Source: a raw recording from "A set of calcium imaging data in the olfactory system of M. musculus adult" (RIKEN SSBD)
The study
Two-photon GCaMP imaging in living adult mice of sensory neurons, their axon terminals in olfactory bulb glomeruli, and mitral/tufted cells, comparing activity during nasal airflow and during odors at several dilutions.

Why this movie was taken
It is one of many recordings across odors, dilutions and airflow conditions, not chosen for what it shows. Tracheotomized mouse, GCaMP3 in mitral/tufted cells (dendrites in glomeruli, inferred); guaiacol 1:1000 (inferred from the label) for 12 s; onset about 55 s, so offset about 67 s (both inferred). Artificial sniffing, one cycle per 0.6 s (inferred), about six frames per cycle; no airflow trace. Both panels show the same 493 x 24 µm strip, 0.66 µm per pixel. Top: fluorescence in gray, fixed contrast. Bottom: dF/F against the 48-53 s mean: black no change, red +30%, yellow +80%, white +150% or more, blue -25%, cyan -50%. It is blurred by 4 µm and the detector offset is not subtracted. 265 frames, 0.105 s apart, each the mean of 3 scans, 48.0 to 75.8 s of an 81 s recording. No motion or bleaching correction; the narrow strip hides most of each structure.

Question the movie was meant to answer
Does calcium in these cells change with the sniff cycle and during the odor, and if so where, when and in which direction?

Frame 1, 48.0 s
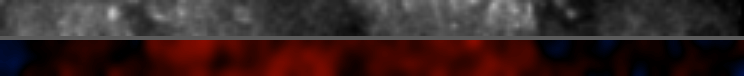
Mitral and tufted cells are the bulb's output neurons. Each sends an apical dendrite into a glomerulus, where its tuft receives glutamate from the axons of sensory neurons sharing one odorant receptor, while periglomerular and other local interneurons shape that input by inhibition. GCaMP3 in the output cells reports calcium that enters with spikes and synaptic drive, smoothed by the indicator's decay over several hundred milliseconds. In other work, nasal airflow alone can drive sensory neurons, partly because they are mechanosensitive, so output cells may follow each sniff without odor. Here the tracheotomy separates breathing from nasal flow, and pulses are drawn every 0.6 s; guaiacol should arrive about 7 s from now.

Brighter, finely textured stretches separated by dim gaps are probably slices of several glomerular tufts; the strip is too narrow to outline them. Before odor, calcium across the two broad bright stretches is already about 10% above the pre-odor mean, up to about 15% in patches of the first, while the dimmer tissue beyond the sharp edge of the second stays near it. This shared elevation fits a sniff-driven peak, but spontaneous activity, a slow baseline drift or a small focus shift could produce it too. One frame cannot decide; repetition at 0.6 s would favor sniff coupling.

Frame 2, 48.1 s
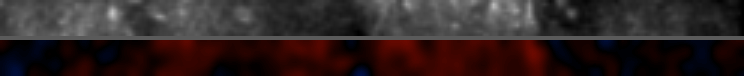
Calcium in the output-cell dendrites is slipping back toward the pre-odor mean, but not equally everywhere. In the first broad stretch the elevation falls within 0.1 s from about 10% to 5%, with parts reaching the mean. The second stretch, up to its sharp edge, goes only from about 9% to 7%, and the dimmer tissue beyond remains near baseline.

A drop this quick argues against slow baseline drift as the whole explanation. If it is real, the two stretches may be different glomeruli whose tufts peak at slightly different times in the sniff, as sensory input latency and local inhibition vary between glomeruli in other work. The zero here is an average over several sniffs rather than a resting level, so halving the elevation does not mean that half of the cells' calcium has cleared; a loss of about 5% of the fluorescence in one frame is within reach of GCaMP3's decay. Noise or a slight focus shift could still contribute. A renewed rise in the first stretch near 48.6 s would support sniff coupling.

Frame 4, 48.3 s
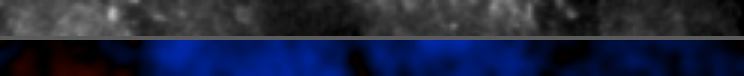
Calcium in the output-cell dendrites falls through the pre-odor mean and below it in the two stretches that had been elevated. Both go from about 5-7% above to about 5% below within one frame, then on to 10-12% below, while a narrow dark gap between them changes less. Because that mean averages many sniffs, this is probably the trough between pulses rather than proof of inhibition below rest. A peak near 48.0 s and a low 0.3 s later fit half a 0.6 s cycle.

The bright tissue beyond the first stretch, at the strip's near end, does not join the fall and is faintly up, by about 2%, so the earlier "first stretch" is better split into two domains, perhaps glomeruli with different sniff phases. A change confined to some domains argues against bleaching or a uniform brightness change, although so small a rise could be noise. The dim tissue beyond the sharp edge also slips by about 5%. So quick a fall is near the fast end for GCaMP3, so pulse-locked tissue movement remains possible. Recovery by 48.6 s would support a rhythm without separating these causes.

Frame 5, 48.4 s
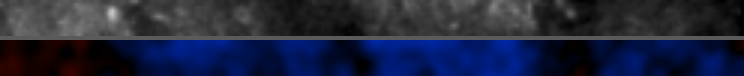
The output-cell dendrites have stopped losing calcium and sit near the low point of their cycle. The second stretch, up to its sharp edge, holds about 12% below the pre-odor mean, and the first stays low, although its far half has edged from about 13% to 8% below. That partial return is small and patchy and lies in dim tissue, so noise or a slight tissue shift could produce it; it is not yet a new rise.

A steep fall followed by a pause fits calcium being cleared between pulses until fresh sensory input arrives, with GCaMP3 smoothing the low point. The near-end domain keeps its faint elevation of about 3%, so its opposite sign lasts into a second frame, though it is still within its noise. It may belong to a glomerulus with a different sniff phase, but tissue movement can also raise one area while lowering another.

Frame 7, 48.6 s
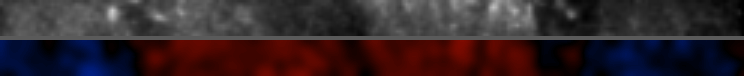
Calcium in the output-cell dendrites rises again about 0.6 s after the first peak, before guaiacol is due, as expected if each airflow pulse drives fresh sensory input to the tufts. The first stretch leads, going from about 9% below the pre-odor mean to 10% above it within 0.1 s, while the second only returns to near the mean and reaches a similar elevation one frame later. The first also faded earlier at 48.1 s, so the two may be glomeruli with different sniff latencies. The slight recovery in the first stretch's far half at 48.4 s now looks like a possible start of this rise.

The near-end domain again moves oppositely, falling to about 5% below the mean, perhaps through inhibition or a later sniff phase. The dim tissue beyond the sharp edge stays slightly low. Bright landmarks do not visibly shift sideways, but pulse-locked focus movement remains possible, and one return is not yet an established rhythm.

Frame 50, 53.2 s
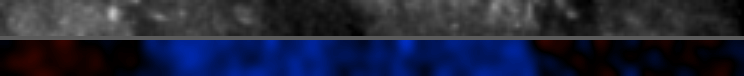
The output-cell dendrites are in the low phase of a rhythm that has held steady since 48.6 s, still before guaiacol is due. In the latest cycle, calcium in the first and second stretches again swings from about 10-12% below the pre-odor mean to a similar amount above it and back in 0.6 s. The peak near 52.8 s falls about seven such periods after the one near 48.6 s. This now makes coupling to the airflow pulses likely and leaves little room for drift or bleaching.

The first stretch keeps its lead, by about 0.04 s on average, as expected of glomeruli with slightly different sniff latencies. The near-end domain stays in antiphase but swings only about 3% either way, so inhibition or a later phase remains plausible. Tissue beyond the sharp edge wanders slowly with no consistent phase. A uniform focus shift explains the staggered timing poorly, but uneven pulse-locked movement could still contribute.

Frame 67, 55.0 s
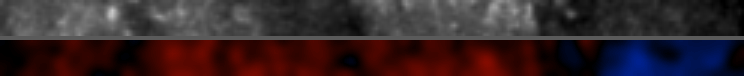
The output cells may be starting to leave their sniff rhythm around the inferred guaiacol onset. The first and second stretches rise again only about 0.4 s after their last rise, one or two frames early, after a shortened trough. They now climb together, without the first clearly leading, and the near-end domain is faintly up rather than down. Their level, about 8-10% above the mean, is no larger than an ordinary sniff peak, so this is not yet an odor response in amplitude. Early odor-driven input or an airflow disturbance as odor is switched in could both advance the rise; the next cycles should help tell.

The dim tissue beyond the sharp edge behaves differently. Its calcium rises spontaneously to about 14% above the mean at 53.5 s, outlasting the sniff peak of its neighbors, then drains away and slips to about 8-9% below by 54.8-55.0 s. A brief burst of spontaneous activity followed by a quiet spell would do this. The slip starts before the inferred onset, so lateral inhibition by odor-activated glomeruli is an unlikely cause, and in such dim tissue a small focus shift could contribute.

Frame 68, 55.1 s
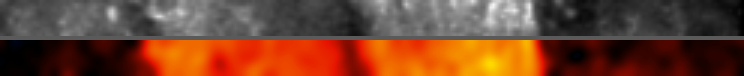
Guaiacol now very probably drives the output cells of both the first and second stretches. Within 0.1 s, calcium in their tufts climbs from about 10% above the pre-odor mean to roughly 40-50% in the first and 50-65% in the second, highest near its sharp edge, well beyond any earlier sniff peak. The advanced rise at 55.0 s therefore looks like the start of this response. Such a fast, joint jump fits synchronous sensory input evoking a burst of spikes in many output cells. One frame cannot show whether it will persist or follow the sniffs.

The response stops abruptly at the near-end domain, which stays close to the mean, and at the sharp edge, while the gap between the stretches rises less. These limits support separate glomeruli with different receptors. The fine texture brightens in place, so movement is an unlikely main cause. Tissue beyond the sharp edge returns to slightly above the mean just as its neighbors activate, so its earlier dip was not inhibition from them.

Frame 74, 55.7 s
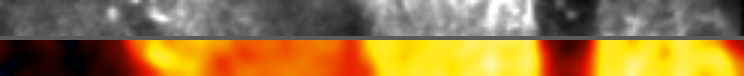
Guaiacol now recruits a third group of output-cell dendrites. Beyond the sharp edge, a narrow gap stays only slightly elevated, but the tissue past it goes from near the mean to about 35-50% within one frame and 80-100% by 55.4 s, revealing fine texture that was almost invisible at rest. The earlier notes should have split this dim region into a gap and a probable third glomerulus. Its start, about 0.1 s behind its neighbors, may reflect weaker or slower sensory input, or brief inhibition as they activate.

The responses differ in time course. The second stretch peaks near 55.3 s at about 90-130%, sags to 60-80% at 55.6 s, then rises again, probably with the next pulse. The third holds a plateau, as sustained firing and slow GCaMP3 decay could produce. The first climbs more slowly, most strongly in its near half, to about 70% at 55.5 s, and slips as the second rises, so the two no longer move together. The near-end domain stays within a few percent of the mean.

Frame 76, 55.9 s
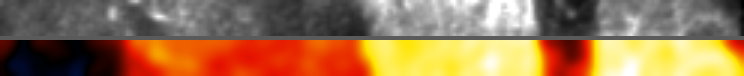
Guaiacol is still strengthening the output of the second and third glomeruli while the first loses calcium. The second goes from about 80-100% above the pre-odor mean to 95-130%, highest near its sharp edge. The third climbs from about 80-100% to 100-130%, with a small focus near 150%, so its earlier plateau was only a pause. Shared growth about 0.6 s after the first odor rise fits a second pulse adding input before calcium from the first has cleared.

The first stretch falls steadily from about 45-80% to 30-55%, including its near half. Before odor it rose with or just ahead of the second, so it may now be missing this pulse's drive. Inhibition recruited by its strongly active neighbors, weaker sensory input or a shifted sniff phase could each explain this. The near-end domain stays within 1-2% of the mean, so there is no sign of odor-evoked inhibition there. The gap's faint rise is mostly along its borders, where the blur mixes in neighboring signal.

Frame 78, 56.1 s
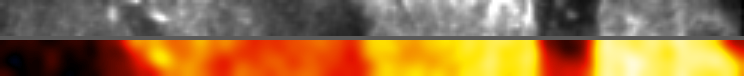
The second glomerulus's output cells are passing the peak of their second odor cycle. Their calcium falls slightly at 56.0 s, then more steeply, from about 95-130% to 65-90% above the pre-odor mean, lowest in the half facing the first stretch. Peaks near 55.3 and 55.9 s, with a sag between, fit sniff-locked bursts riding on calcium that has not yet cleared. The third glomerulus has barely begun to sag from its peak of about 120%. It also started later, so it may simply be following the same pulse with a delay; input or firing that outlasts the pulse, or slower calcium clearance, are alternatives.

The first stretch turns upward as the second falls, mainly in its near half, where a small focus rises from about 55% to 80%. This weakens the earlier idea that it missed the pulse's drive; a delayed phase now fits better, perhaps set by later input or by release from inhibition. The near-end domain varies by only about 3%, within its flicker. Such opposite changes, with landmarks in place, argue against bleaching or a uniform focus shift.

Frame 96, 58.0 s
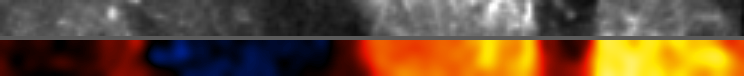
Guaiacol no longer holds all three glomeruli active: between 56.1 and 58.0 s the first stretch's output cells lose their response while the odor is presumably still present. Their calcium falls in steps from about 50% above the pre-odor mean to near it by 57.4 s, then to about 5% below, still above their pre-odor troughs. The small humps left on this decline, 5% or less, come at the second glomerulus's troughs, opposite to their pre-odor order. They could be delayed input or release from inhibition, but the near-end domain ripples the same way by about 3%, so part may be shared light or movement. Local inhibition, sensory adaptation or weaker transmitter release could each end the response; a level just below the mean need not be inhibition below rest.

The second glomerulus still swings with the sniff, from about 87% at 57.6 s to 54% now. The third swings less, between about 80 and 100%, and turns about 0.1 s later. Both are somewhat lower than before, but their persistence argues against odor loss or bleaching as the first stretch's cause.

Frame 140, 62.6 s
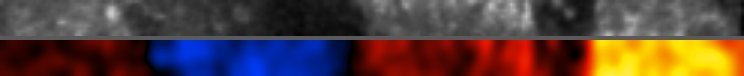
With guaiacol presumably still present, the three glomeruli have diverged further. The first stretch's output cells now stay about 16-19% below the pre-odor mean through a whole sniff, below their earlier troughs of 12-14%, with only a 1-2% ripple opposite to the second, so even their airflow response is lost. Inhibition could clamp them, or adaptation or spike failure in strongly driven sensory neurons could remove their input. In other work, suppressed calcium in output cells nearly always came with reduced glutamate input to them, which favors lost input [PMC8059884]. This low still need not lie below true rest, because slow GCaMP3 decay probably kept pre-odor troughs above the no-input level.

The second glomerulus still follows the sniff, but swings only between about 5-10% and 30%. Most of its sustained odor elevation has gone, leaving a swing close to its pre-odor size.

The third remains at about 55-75%, after a further step down near 61.6 s, and still follows each pulse about 0.1 s after the second. Its persistence argues for glomerulus-specific adaptation or inhibition rather than odor loss or general bleaching. The near-end domain, still in antiphase to the second, has crept up by about 3-5%.

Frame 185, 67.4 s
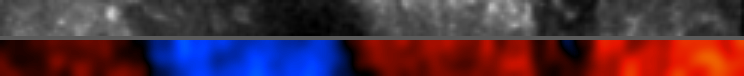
Guaiacol drive is probably ending near the inferred odor offset, and the glomeruli react in opposite ways. In the third, output-cell calcium, 55-75% above the pre-odor mean at 62.6 s and still about 60% at 66.8 s, halves to about 30% in the latest cycle, without the delayed sniff peak seen earlier. That fits calcium clearing after odor input stops, faster than the slow decline before it.

The second glomerulus had been weakening, its sniff peaks shrinking from about 30% to only 10% at 66.7 s and its troughs sinking to about 7% below the mean, so its sustained odor elevation was gone. Its newest pulse reverses that: calcium jumps from the trough at 67.0 s to about 24% at 67.3 s, almost twice the preceding swing. Airflow drive persists and may be growing, as release from inhibition by the fading third glomerulus, or relief of its own sensory neurons from odor, could allow; one cycle cannot tell.

The first stays about 17-21% below without a sniff peak, so its silence has outlasted most of the odor period. Quick recovery once odor clears would favor release from inhibition; slow recovery, sensory adaptation. The near-end domain remains antiphase, reaching about 12% at the second's trough, on a baseline that has crept up by about 5%.

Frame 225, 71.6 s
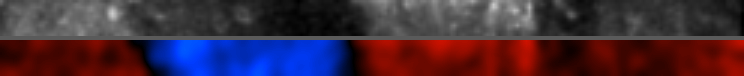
The second glomerulus rebounds after guaiacol. From 67.8 to 69.1 s each pulse lifts its output-cell calcium to about 46% above the pre-odor mean, against 10% late in the odor and 10-14% before it, and the troughs rise to about 10-14%. The rebound then shrinks cycle by cycle, to peaks near 30% at 71.5 s and troughs near the mean, while keeping the 0.6 s rhythm. Its start as the third glomerulus collapses fits release from lateral inhibition. Alternatively, its sensory neurons may have been adapted or near spike failure, and thinning residual odor now drives them better.

The third falls to about 20% by 67.9 s and 10% now, as expected once odor input ends. What modulation remains is weak and highest at the second's trough, the reverse of its phase during odor.

The near-end domain gains as well, from about 7% late in the odor to 15-17% on average at 68-70 s, peaking at each trough of the second, then eases toward 10%. A step tied to odor loss fits disinhibition better than slow focus drift.

The first instead deepens slightly, to 20-22% below the mean, and stays flat though its neighbor is quiet. That argues against brief inhibition needing the third glomerulus; lasting sensory adaptation fits better, with inhibition from the rebounding second possible.

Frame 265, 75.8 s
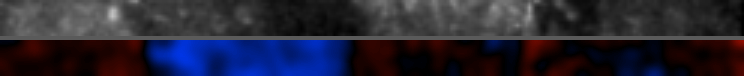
The first stretch's output cells are beginning to follow the sniff again, from about 6.5 s after the inferred guaiacol offset. Their calcium, flat at 20-23% below the pre-odor mean until about 73.5 s, rises with four successive pulses, each a little higher: about 17% below at 73.8 s, 14% at 74.3 s, 12% at 75.0-75.1 s and 8% at 75.6 s, sinking to about 19-20% below between the later ones. Each rise leads the second glomerulus's by about 0.1 s, its pre-odor order. Growth over several cycles makes this recovery rather than noise, and such a slow return fits sensory adaptation or spike failure wearing off better than brief inhibition; lingering inhibition or residual odor remains possible.

The second glomerulus's rebound has run down, its peaks falling from about 29% at 71.5 s to 11-14%, with troughs about 10% below the mean, close to its pre-odor range. Fading of the rebound while the first recovers also allows inhibition from the second to have held the first down. The third is within about 5% of the mean, so its odor response has essentially cleared; it and the near-end domain, now back to about 5%, vary weakly, highest at the second's trough.

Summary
Mitral and tufted cells receive sensory input in glomeruli, and their calcium reports that input after local inhibition has shaped it. Before odor, the first and second stretches, probably separate glomeruli, swing about 10-12% either side of the mean every 0.6 s, the first leading by about 0.04 s. A near-end domain moves in antiphase by about 3%, and the third has no consistent rhythm.

At 55.0-55.1 s, guaiacol very probably drives the first two glomeruli, and the third follows about 0.1 s later. The second and third reach about 100-130% near 55.9 s. The first peaks near 70%, returns near the mean by 57.4 s, then settles 15-22% below it without its sniff peak. The second adapts until its pulses reach only 10% at 66.7 s. The third declines slowly, then halves within about 0.6 s near 67 s. As it drops, the second rebounds: its pulses reach about 46% at 67.8-69.1 s and fade to pre-odor size by about 75 s. The near-end domain also rises, to about 15-17%. The first regains its sniff rhythm from about 73.7 s, its peaks growing over four cycles.

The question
Yes, in a glomerulus-specific way. Calcium very likely follows the sniff in the first and second glomeruli before odor: both are low at 48.4 s and high at 48.0 and 48.6 s, with a fitted period of 0.60 s. During odor, the second and third rise strongly (55.7 s), whereas the first rises and then falls below the mean (58.3 s). The third follows each pulse throughout the odor, about 0.1 s after the second. The near-end domain barely responds until odor ends. Three other trials with the same label show the same sequence, including the rebound and the first's slow return, so it is reproducible. Without an airflow trace, motion correction or an odor-free control, absolute sniff phase, true inhibition and the exact odor times remain unsettled.

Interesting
1. The first glomerulus loses its odor response within about 2.5 s and its airflow response until some 6.5 s after odor. Sensory neurons there may adapt or enter spike failure, or prolonged inhibition may hold the output cells down. In other work, suppressed output-cell calcium nearly always came with reduced glutamate input [PMC8059884], and habituation after 30 s of odor was traced to the sensory neurons and lasted minutes [PMC4585128]. The loss is certain, its cause is not. Imaging axon terminals and output cells together, across dilutions and with local GABA receptor block, would separate these.

2. The second glomerulus's airflow response overshoots after odor, to about one and a half times its pre-odor swing on a raised baseline. Release from inhibition by the third glomerulus, or sensory neurons working better as residual odor thins, could cause it. The event is certain, the cause open. A slow washout at several dilutions while imaging the axon terminals would tell them apart.

3. The third glomerulus has no consistent airflow rhythm before odor, yet responds strongly to guaiacol and follows the sniff during it. Its sensory neurons may be weakly mechanosensitive but odor-sensitive. I am moderately sure. Comparing odor-free airflow at several rates with steady odor flow would test this.

4. The near-end domain stays weakly antiphase to the second glomerulus and rises when odor ends. This could be lateral inhibition and its release, or a later sniff phase, but pulse-locked focus movement could still make the antiphase ripple, so my confidence in its cause is low. Adding a calcium-insensitive red marker, recording airflow and blocking inhibition would distinguish them.

